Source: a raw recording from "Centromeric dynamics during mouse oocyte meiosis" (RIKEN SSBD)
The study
A collection of confocal time-lapses of mouse oocytes on SUMO, PIAS ligases, Sgo2 and PP2A at centromeres, and on centromeric cohesion.

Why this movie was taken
It is one of several recordings of oocytes expressing dominant-negative PIAS tethered to kinetochores through CENP-C. In this one the linker is, by its name, a cleavable fragment of Rec8 (a meiotic cohesin subunit); sister recordings use a version named non-cleavable (nc), presumably for comparison. Left panel: fluorescence, maximum projection of 10 planes 2.6 µm apart; green is mNeonGreen on the fusion, magenta is H2B-mCherry (chromosomes). Right panel: transmitted light, middle plane only. 0.119 µm per pixel, field 30 µm. 161 frames, about 5.86 min apart, 0 to 937.1 min; the meiotic stage at time 0 is not recorded and no treatment time is given. Limits: 8 frames are missing and black; whole-field jumps are probably the microscope re-centring; images are smoothed, gamma 0.8, with one fixed contrast per channel, so a weak green channel may be mostly background; bleaching is uncorrected; depth is lost in the projection.

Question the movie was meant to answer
Where and when, if at all, is the green fusion signal seen relative to the chromosomes, and how do the chromosomes behave over the recording?

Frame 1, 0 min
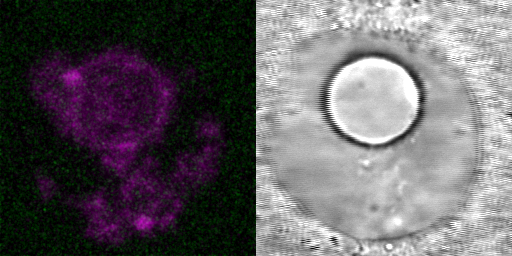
The oocyte is still in prophase I: its nucleus, the germinal vesicle, is intact, with a smooth boundary in transmitted light separating clear nucleoplasm from granular cytoplasm and enclosing one large nucleolus. H2B-mCherry marks decondensed chromatin that partly rings the nucleolus and spreads through the nucleoplasm as diffuse clumps. A few brighter spots are probably chromocentres, where pericentric heterochromatin clusters. No individual bivalents are resolved.

In mouse oocytes generally, CDK1 activation ends this arrest: the envelope breaks down and bivalents condense and attach to a spindle. Each bivalent is held together by crossovers and by Rec8 cohesin on the arms. At anaphase I, separase cleaves arm Rec8, while Sgo2-PP2A protects centromeric Rec8 so that sister chromatids stay paired until meiosis II.

The fusion uses CENP-C to bring dominant-negative PIAS to kinetochores, presumably to disturb local SUMO ligase activity. The Rec8 linker should let separase cut the construct, whereas the nc version should stay whole. If the parts run in the order of the name, mNeonGreen-PIAS-Rec8-CENP-C, a cut would free mNeonGreen with PIAS and leave CENP-C behind, so loss of kinetochore foci would be the expected sign of cleavage. A linker this close to the centromere might, however, share in Sgo2-PP2A protection.

For now, mNeonGreen shows only faint speckle inside and outside the nucleus, with no centromere-like foci. The fusion may be scarce or not yet expressed, or too dim at this contrast.

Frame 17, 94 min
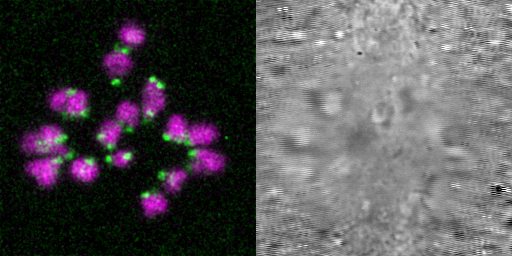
The oocyte has resumed meiosis. Germinal vesicle breakdown began early: by 18 min the nucleolus had gone and the clear nucleoplasm had a crumpled outline, which was largely lost to granular cytoplasm by 23 min. CDK1 activity probably drives this. Chromatin condensed into threads, then by 64-94 min into compact bodies, mostly bivalents, that moved apart. Unlabelled microtubules probably spread them; there is no metaphase plate yet, so this looks like early prometaphase I.

mNeonGreen foci were absent at 18 min, first appeared on chromatin as faint spots at 23 min, were distinct at 29 min and brightened steeply by 47 min. They now sit at chromosome edges, some paired or at opposite ends of one bivalent, as expected for kinetochores. Such quick loading after breakdown suggests that existing fusion gained access to centromeres, or that CENP-C binding strengthened in M phase, though continuing synthesis could contribute. The foci persist, consistent with an uncut linker while separase is presumably inactive.

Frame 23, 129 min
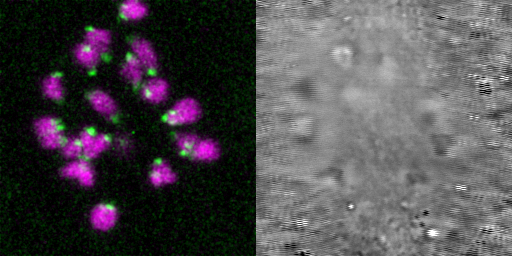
The oocyte stays in prometaphase I, and its bivalents jostle without congressing. They shift independently over a few minutes: neighbours pair up and part, and the lowest one moves outward after 117 min while the lower-right one does not follow. This is probably motor-driven movement on unlabelled microtubules, with attachments made and lost.

The outer bivalents form a loose ring, and many of their mNeonGreen foci face its centre, with chromosome arms outward. In mouse oocytes generally, early microtubules gather into a central mass, kinetochores point toward it, and arms are pushed outward, so a similar arrangement is likely here, although the projection hides depth. One inner bivalent is different: by 123 min it is drawn out with a focus at each end, suggesting its homologous kinetochores are pulled in opposite directions. It looks shorter, with dimmer foci, at 129 min, so any tension may be brief, or it may have tilted.

The foci persist on chromosomes, so the fusion remains at kinetochores, with no sign of homologue separation.

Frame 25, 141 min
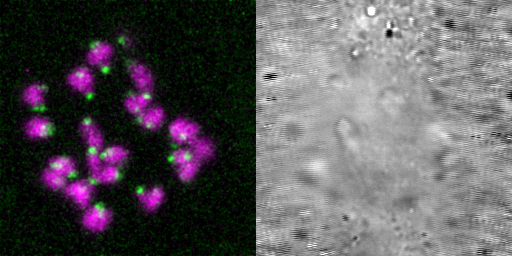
The oocyte remains in prometaphase I, with bivalents changing partners and orientation but not forming a plate. The two right-hand bivalents come together by 135 min, with mNeonGreen foci gathered where they meet. The topmost bivalent fades by 141 min, while a faint one near the centre is apparently replaced by brighter bodies, so some movement is probably through depth.

The inner bivalent lengthens again by 135 min and has a distinct focus at each end at 141 min, another body lying end to end below it. Its shorter form at 129 min may therefore have been tilt rather than lost tension, although renewed pulling is possible.

By 141 min the lower-right bivalent's focus projects beyond its H2B signal toward the centre, as two upper-left bivalents' foci already did. Probably microtubules pull these kinetochores inward and stretch centromeric chromatin too thin to see. The fusion stays at chromosomes, and no homologues clearly separate.

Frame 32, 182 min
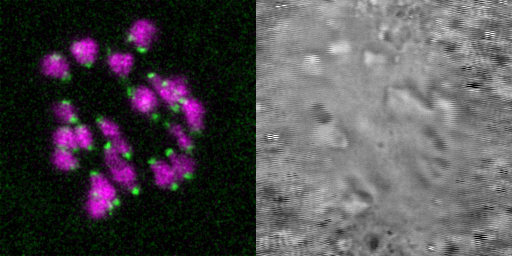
The oocyte remains in prometaphase I, but more bivalents now come under opposed pull along a shared direction, suggesting that the microtubule mass is becoming bipolar. Near the centre, two bivalents lie side by side and partly overlap at 152 min. By 164 min they are drawn out end to end, each with mNeonGreen foci at both tips, and they stay stretched and nearly parallel through 182 min. One narrows at mid-length at 176 min, as expected if its homologues are pulled apart while crossovers and arm cohesin still hold. Smaller bivalents on the right also lengthen, with foci at opposite ends on a similar slant.

This is not yet congression: several upper bivalents stay rounded, with foci mostly facing inward, probably not yet bioriented, although tilt could also make them look round. The left group lines up by 152-164 min, then regroups. The fusion remains at chromosome ends, consistent with an uncut linker, and no homologues separate.

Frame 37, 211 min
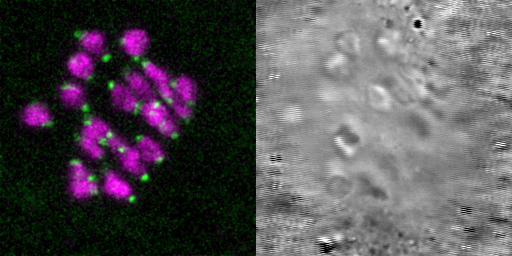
The oocyte is still in prometaphase I, but biorientation is spreading and the chromosome ring is closing, which suggests that the microtubule mass is organising into a bipolar spindle. The pull on the central pair now extends to its neighbours. A left-hand bivalent joins that row by 193-199 min, and by 211 min several right-hand bivalents lie side by side on the same slant, many with mNeonGreen foci at opposite tips. The gap between the central row and the right-hand group narrows mostly after 193 min, probably as opposing forces draw bivalents inward.

Even some rounded upper bivalents appear to have foci on opposite sides along this slant at 211 min, so tension may be reaching them too, although overlap makes some foci hard to assign. Others lag: one on the far left stands apart at 205-211 min, its visible focus facing inward, probably not yet bioriented.

No single plate has formed. The fusion remains at kinetochores and no homologues clearly separate, so there is still no sign of separase activity.

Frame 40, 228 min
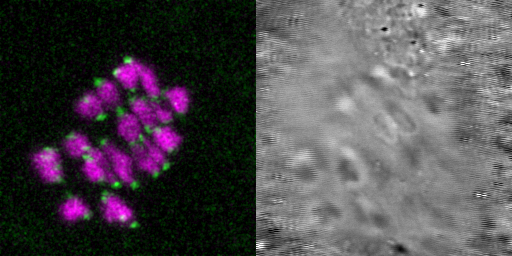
The oocyte is still in prometaphase I, but its bivalents are gathering into a loose belt, a step toward the first metaphase plate. The belt runs across the shared slant of the stretched bivalents, as expected if a bipolar spindle lies along that slant. Bivalents already link the central row to the right-hand group along the lower-right side at 217 min; the opening that remains lies on the inner, left side and shrinks by 228 min as the upper bivalents close in. Several mNeonGreen foci now line up along the belt's lower-right edge, so these kinetochores probably face the same pole.

Congression is uneven. The upper-left bivalents move closer to the belt but remain on its outer side, and the two lowest are still separated from it by a gap. On the far left, two bodies seen at 223 min appear as one larger body at 228 min, probably overlapping in depth, so its opposite foci do not prove biorientation.

The fusion stays at kinetochores during this gathering, and no homologues separate.

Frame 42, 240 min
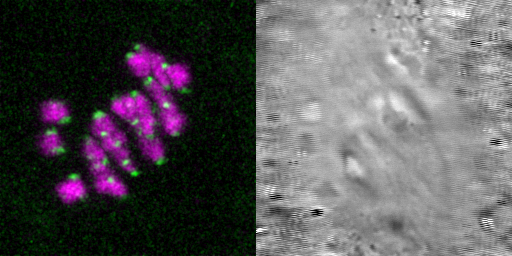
The oocyte remains in prometaphase I, and its spindle, probably bipolar, now imposes a common axis on most bivalents. The looser group at 234 min resolves by 240 min into nearly parallel files along the earlier slant, with chromatin-poor lanes between them. mNeonGreen foci lie at file tips and at intervals within, as expected if bioriented bivalents lie end to end or overlap in depth along microtubule bundles. Their spread along this axis means that orientation is ahead of congression: there is still no single plate. Rotation of the whole assembly may have made the order look more sudden.

The two upper-left bivalents no longer lie outside, and one of the lowest pair joins a file. Three bodies remain apart on the left side. Two of them come from the larger body at 228 min; because two were already visible at 223 min, overlapping bivalents parting is likelier than homologue separation. The fusion stays at kinetochores, giving no sign of anaphase or linker cleavage.

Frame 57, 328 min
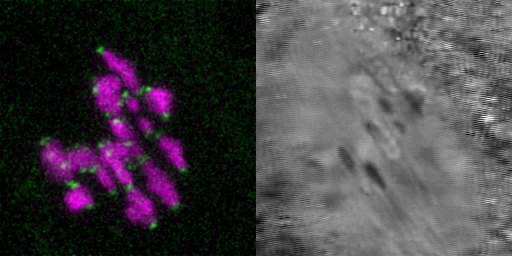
The spindle draws the bivalents into a plate-like belt, but the alignment does not hold, so the oocyte is still in prometaphase I. By 258-269 min the separated left-hand bodies are rejoining the group. By 299 min most bivalents lie side by side, with many mNeonGreen foci along both faces of the belt, as expected if most are bioriented. Faint streaks along the bivalents' long axis in transmitted light support a bipolar spindle.

By 316-328 min the belt loosens: one stretched bivalent juts toward the upper pole, others extend the opposite way, and the lowest one stands apart again. Unbalanced or changing kinetochore attachments could cause this, though spindle tilt may exaggerate it. This is not an organised anaphase, because many stretched bodies keep foci at both ends and no two chromosome sets form. Two small bodies appear in the gaps; they could be small bivalents, chromosomes caught between the widely spaced planes, or homologues that separated early. The fusion remains at kinetochores, so cleavage is not evident.

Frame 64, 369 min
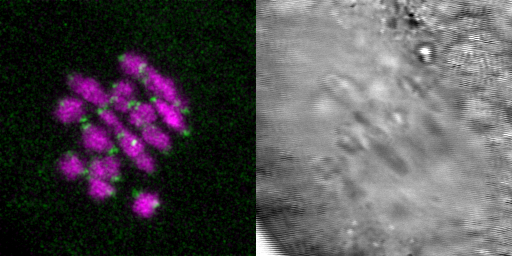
The oocyte is still in prometaphase I: its spindle, probably bipolar, keeps most bivalents under opposed pull, but they have not settled into one plate. By 351-357 min most have regathered into a broad belt across the axis of stretch, with mNeonGreen foci at many opposite tips, so the loosening at 328 min was partly reversible. That axis tilts mainly between 328 and 340 min, probably because the whole spindle rotates.

Alignment keeps being gained and lost. The stretched upper-left bivalent lies outside at 351-357 min but is drawn in by 369 min. A rounded body, meanwhile, leaves the lower cluster by 363 min and stands alone at 369 min with two foci on its inward and right sides, probably through a changed or unbalanced attachment.

The two small bodies do not persist as a separate pair, which favours overlap or sampling between planes over early homologue separation. The fusion stays at kinetochores and no chromosome sets part, so there is no sign of anaphase or linker cleavage.

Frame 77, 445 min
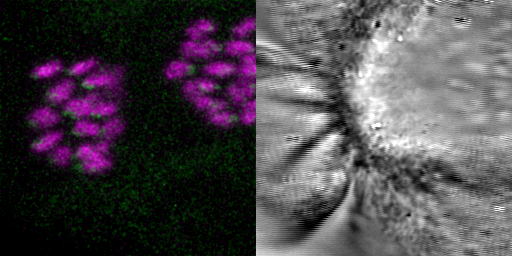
The oocyte enters anaphase I between 433 and 445 min. At 439 min a curved row of chromosomes has begun to part from the rest, many of its mNeonGreen foci on its outer edge. By 445 min the chromosomes lie in two groups about 5 µm apart, the second cut by the field edge, and individual bodies are shorter than the stretched bivalents were. Many visible foci sit on the side facing away from the other group, as expected if kinetochores lead homologues to opposite poles after separase cut arm Rec8. In transmitted light a curved dark boundary with radiating folds now lies beside the fully visible group, and little cytoplasmic haze surrounds that group, so it is probably being carried into a forming polar body; a focus change accompanies this, so it is not certain.

Before this, the spindle axis rotated by 410-422 min and bivalents gathered into parallel files. Several rounded ones stayed on one side at 433 min, so alignment was still loose just before separation. Mouse oocytes in general can enter anaphase with a few misaligned bivalents [PMC3898714].

The fusion persists at kinetochores. Its foci had already fallen to less than half their early-prometaphase brightness by 439 min, before clear segregation and while H2B-mCherry held steady, and they roughly halve again at 445 min. Bleaching or gradual loss must explain most of the early fall. The later step could include separase cleavage, but H2B-mCherry dims slightly in the same frame, so defocus contributes, and a sister oocyte with the non-cleavable linker shows a similar fall across its first division.

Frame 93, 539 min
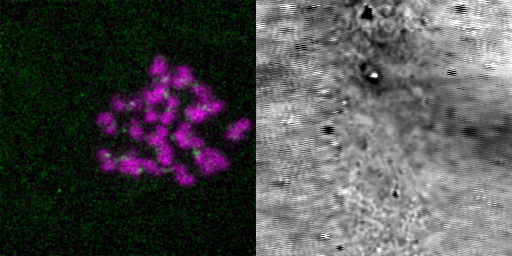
The oocyte has very probably completed chromosome segregation in meiosis I and entered prometaphase II. The two sets keep parting, with the gap between them growing to about 12 µm at 451 min and 14 µm at 457 min. In transmitted light a dark boundary runs between them, and at 451 min one set lies in a rounded compartment, as expected for polar body extrusion. By 463 min only one set is in view, a compact mass with a pointed side, as around telophase I, when mouse oocyte chromosomes generally clump without rebuilding a nucleus. Which set this is cannot be read directly. It leaves the field by 480 min, granular cytoplasm fills the view, and its reopening is missed.

From 533 min, and fully in view at 539 min, a scattered set of roughly twenty or slightly more bodies is present, some two-lobed, with no plate. Twenty sister-chromatid pairs (dyads) would be expected in the egg. Rising CDK1 activity and a re-forming spindle probably spread them, but overlap prevents an exact count or exclusion of single chromatids, and continuity with the earlier mass is inferred.

Dim mNeonGreen foci persist on the mass and beside or between the scattered bodies, about as bright as at 445 min, so some tagged fusion remains near centromeres after separase probably acted. Cleavage may be incomplete or new fusion may have loaded. In other mouse oocytes centromeric Rec8 stays protected until late telophase I, when its cleavage splits sister kinetochores [PMC8629431]; a protected linker would help explain lasting foci, and split kinetochores would each carry a dimmer one.

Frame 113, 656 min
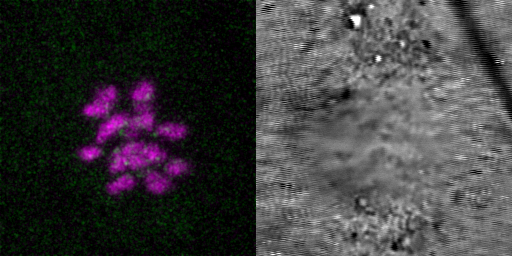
The egg, probably still in prometaphase II, gathers its scattered chromosomes into a smaller cluster but does not form a clear side-on plate. The set spans about 24 µm at 551 min and draws in quickly to an open ring about 17 µm long by 562-568 min. It then shortens slowly, to about 14 µm at 656 min, so most compaction is early. One body with its own mNeonGreen focus stands about 6 µm from the others at 562 min and is no longer separate at 568 min, probably a lagging dyad drawn in or lost from the imaged depth. Microtubules of a re-forming spindle probably pull the dyads inward. Many foci face the ring's interior at 580-615 min with chromatin outside, recalling prometaphase I. By 656 min the hole has filled and bodies lie side by side at varied angles. A tilted or end-on plate is possible.

In transmitted light, a smooth zone surrounds the chromosomes between granular cytoplasm, as expected where a spindle excludes organelles. The nearby curved edge is probably the cortex, its widening gap from the chromosomes perhaps partly a focal change. H2B-mCherry signal shows at the field margin beyond this edge at 562 and 586-592 min; it is probably first polar body chromatin.

Foci weaken by 638-656 min but remain more numerous on chromosomes than background noise would give; bleaching or gradual loss of the fusion could explain the fading. No second separation is visible.

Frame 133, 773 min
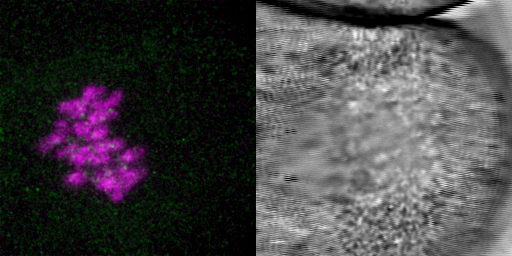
The egg's spindle brings its chromosomes into something close to a metaphase II plate, which then either tilts or loosens. By 674 min the bodies lie in slanting rows. By 715 min they form a narrow column about 14 µm long and 7 µm wide, with one body still jutting out. Smooth cytoplasm extends from both faces of the column and granular cytoplasm lies beyond its ends, as expected if a bipolar spindle runs across it. Microtubules attached to opposite sister kinetochores probably balance most dyads there.

The set broadens again by 732 min and is 11-12 µm wide at 773 min, while its length barely changes. Rotation of an intact plate out of side view would explain this, and the rounder bodies at 756 min fit, but real loss of alignment cannot be excluded.

No two sets part, so sister separation is not seen, consistent with the usual metaphase II arrest. Pale mNeonGreen spots remain on the chromosomes, roughly twice as many as background noise would give, so some fusion probably still sits at centromeres, although single spots are often hard to tell from noise.

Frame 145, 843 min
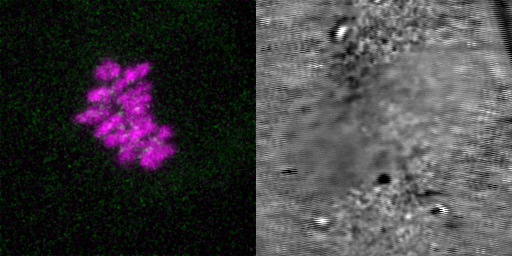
The egg's spindle draws its chromosomes back toward a metaphase II-like arrangement after a brief opening, and no sister sets separate. The band is bent at 785 min, opens by 797-808 min into rounder bodies with gaps, then closes from 820 min. By 832-843 min slender bodies lie side by side across the band with smooth cytoplasm on both faces. The band stays about 14 µm long and, at up to 11 µm wide, is no narrower than while open, so its bodies have regrouped without forming a tight side-on plate. Opposed microtubule pull on sister kinetochores probably stretches them. The quick regrouping at unchanged width favours spindle tilt over lasting misalignment at 773 min, though transient loosening is possible. The two columns seen at 808-814 min rejoin, so they were not anaphase II.

At 791-808 min an H2B-mCherry body lies beyond the dark boundary, inside a separate rounded compartment pressed against the egg. It is probably first polar body chromatin, which strengthens the case for completed meiosis I; a neighbouring cell is not excluded.

Pale mNeonGreen spots persist among the chromosomes, about twice as many as noise would give, several in the band's interior, where sister centromeres would lie.

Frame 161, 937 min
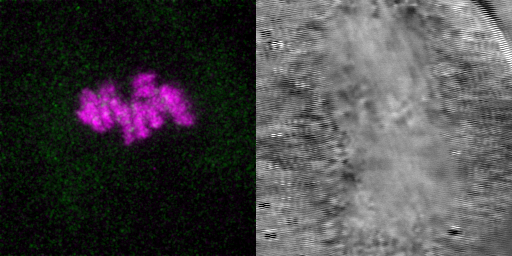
The egg remains at a metaphase II-like stage to the end of the recording. Its chromosomes first tighten into a narrow plate: the band, about 11 µm wide at 849-855 min, is 6-7 µm wide by 867-873 min. The spindle meanwhile rotates and carries the plate with it. The plate turns by roughly 60° by 914 min, most of it after 873 min, yet stays about 14 µm long. The smooth zones on both faces turn with it, and fine streaks cross the plate at 908-920 min, probably spindle fibres. The visible cortex turns less, so whole-egg rolling is an incomplete explanation. The spindle axis goes from pointing toward that cortex to lying more nearly along it, as mouse metaphase II spindles usually lie, though only a short edge is visible.

Alignment is dynamic: a body at one end stands off at 890 min and has rejoined by 908 min, and the flat plate of 920 min is bent by 937 min, through tilt or uneven pulling. No sister sets separate, consistent with metaphase II arrest.

Pale mNeonGreen spots remain within the plate to the last frame, about twice as many as noise would give, so residual fusion at sister centromeres is likely. Their faintness alone cannot show how much linker was cleaved.

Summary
The oocyte uses spindle forces to orient chromosomes and cohesin to hold them together until segregation. At 0 min it is in prophase I. Its germinal vesicle breaks down by 18-23 min, and bivalents condense by 64-94 min. They first form a loose ring with many kinetochores facing inward. From about 164 min several stretch along a shared axis with mNeonGreen foci at both tips (182 min), as expected when opposed microtubules pull while crossovers and arm Rec8 hold. Bivalents gather into a belt by 299 min, loosen at 328 min and regather by 351-357 min. Chromosomes begin to part at 439 min, lie in two groups at 445 min and are about 14 µm apart at 457 min with a dark boundary between them: anaphase I, very probably with polar body extrusion. A compact mass follows at 463 min. Scattered bodies at 533-539 min are probably dyads in prometaphase II, although chromosomes were out of the field at 480-510 min. They draw together by 568 min, form a metaphase II-like plate by 715 min that tilts or loosens, then tighten again by 867 min as the plate rotates. Sister separation is not seen by 937 min. The spindle itself is unlabelled and inferred.

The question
Largely answered. The fusion is not visibly enriched on chromatin at 0-18 min. Foci appear faintly at 23 min, are bright by 47 min and stay at chromosome edges and tips throughout meiosis I (182, 328 min), as expected for kinetochores. They fade to under half before clear segregation, halve again at 445 min, and remain as weak spots on the chromosomes to 937 min, about twice as many as noise would give. Chromosome behaviour is clear until 457 min: condensation, stretching, unstable alignment and anaphase I. Return of the same set afterwards is inferred. If mNeonGreen lies on the PIAS side of the linker, as the name suggests, lasting foci mean that removal was incomplete or fusion was reloaded. Dimming does not prove cleavage: most precedes anaphase, and one sister oocyte with the non-cleavable linker dims similarly across its first division and also keeps weak foci. Another oocyte with the cleavable linker loses its foci by the end, so oocytes differ and a few recordings cannot settle it. PIAS effects cannot be judged without controls lacking dominant-negative PIAS.

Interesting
1. Faint foci appear within about 6 min of the first frame without a nucleolus. Existing fusion may gain access to centromeres, or CENP-C binding may strengthen in M phase. The timing is clear, the cause uncertain. Blocking translation after fusion has accumulated but before breakdown, or photobleaching early foci, would separate loading from synthesis.

2. The belt forms, loosens and regathers before anaphase I, with several rounded bivalents still to one side at 433 min, one frame before chromosomes start to part. Attachments may be unstable, or the checkpoint may tolerate misalignment. I am fairly confident of the changes, less of the cause, because tilt contributes. Labelled microtubules, finer z-sampling, Mad2 imaging, and uninjected and PIAS-inactive controls would test this.

3. As foci fade, diffuse mNeonGreen haze in the cytoplasm rises, but most of the rise comes before anaphase I, and it also rises in two sister oocytes with the non-cleavable linker. Cleavage by anaphase separase therefore need not be its source; continued expression or autofluorescence is likelier. In other mouse oocytes centromeric Rec8 is protected until late telophase I [PMC8629431], so the linker at kinetochores may be partly shielded too. Measuring focal and total signal in many cleavable and nc oocytes, with separase inhibition and Sgo2 removal, would test this.

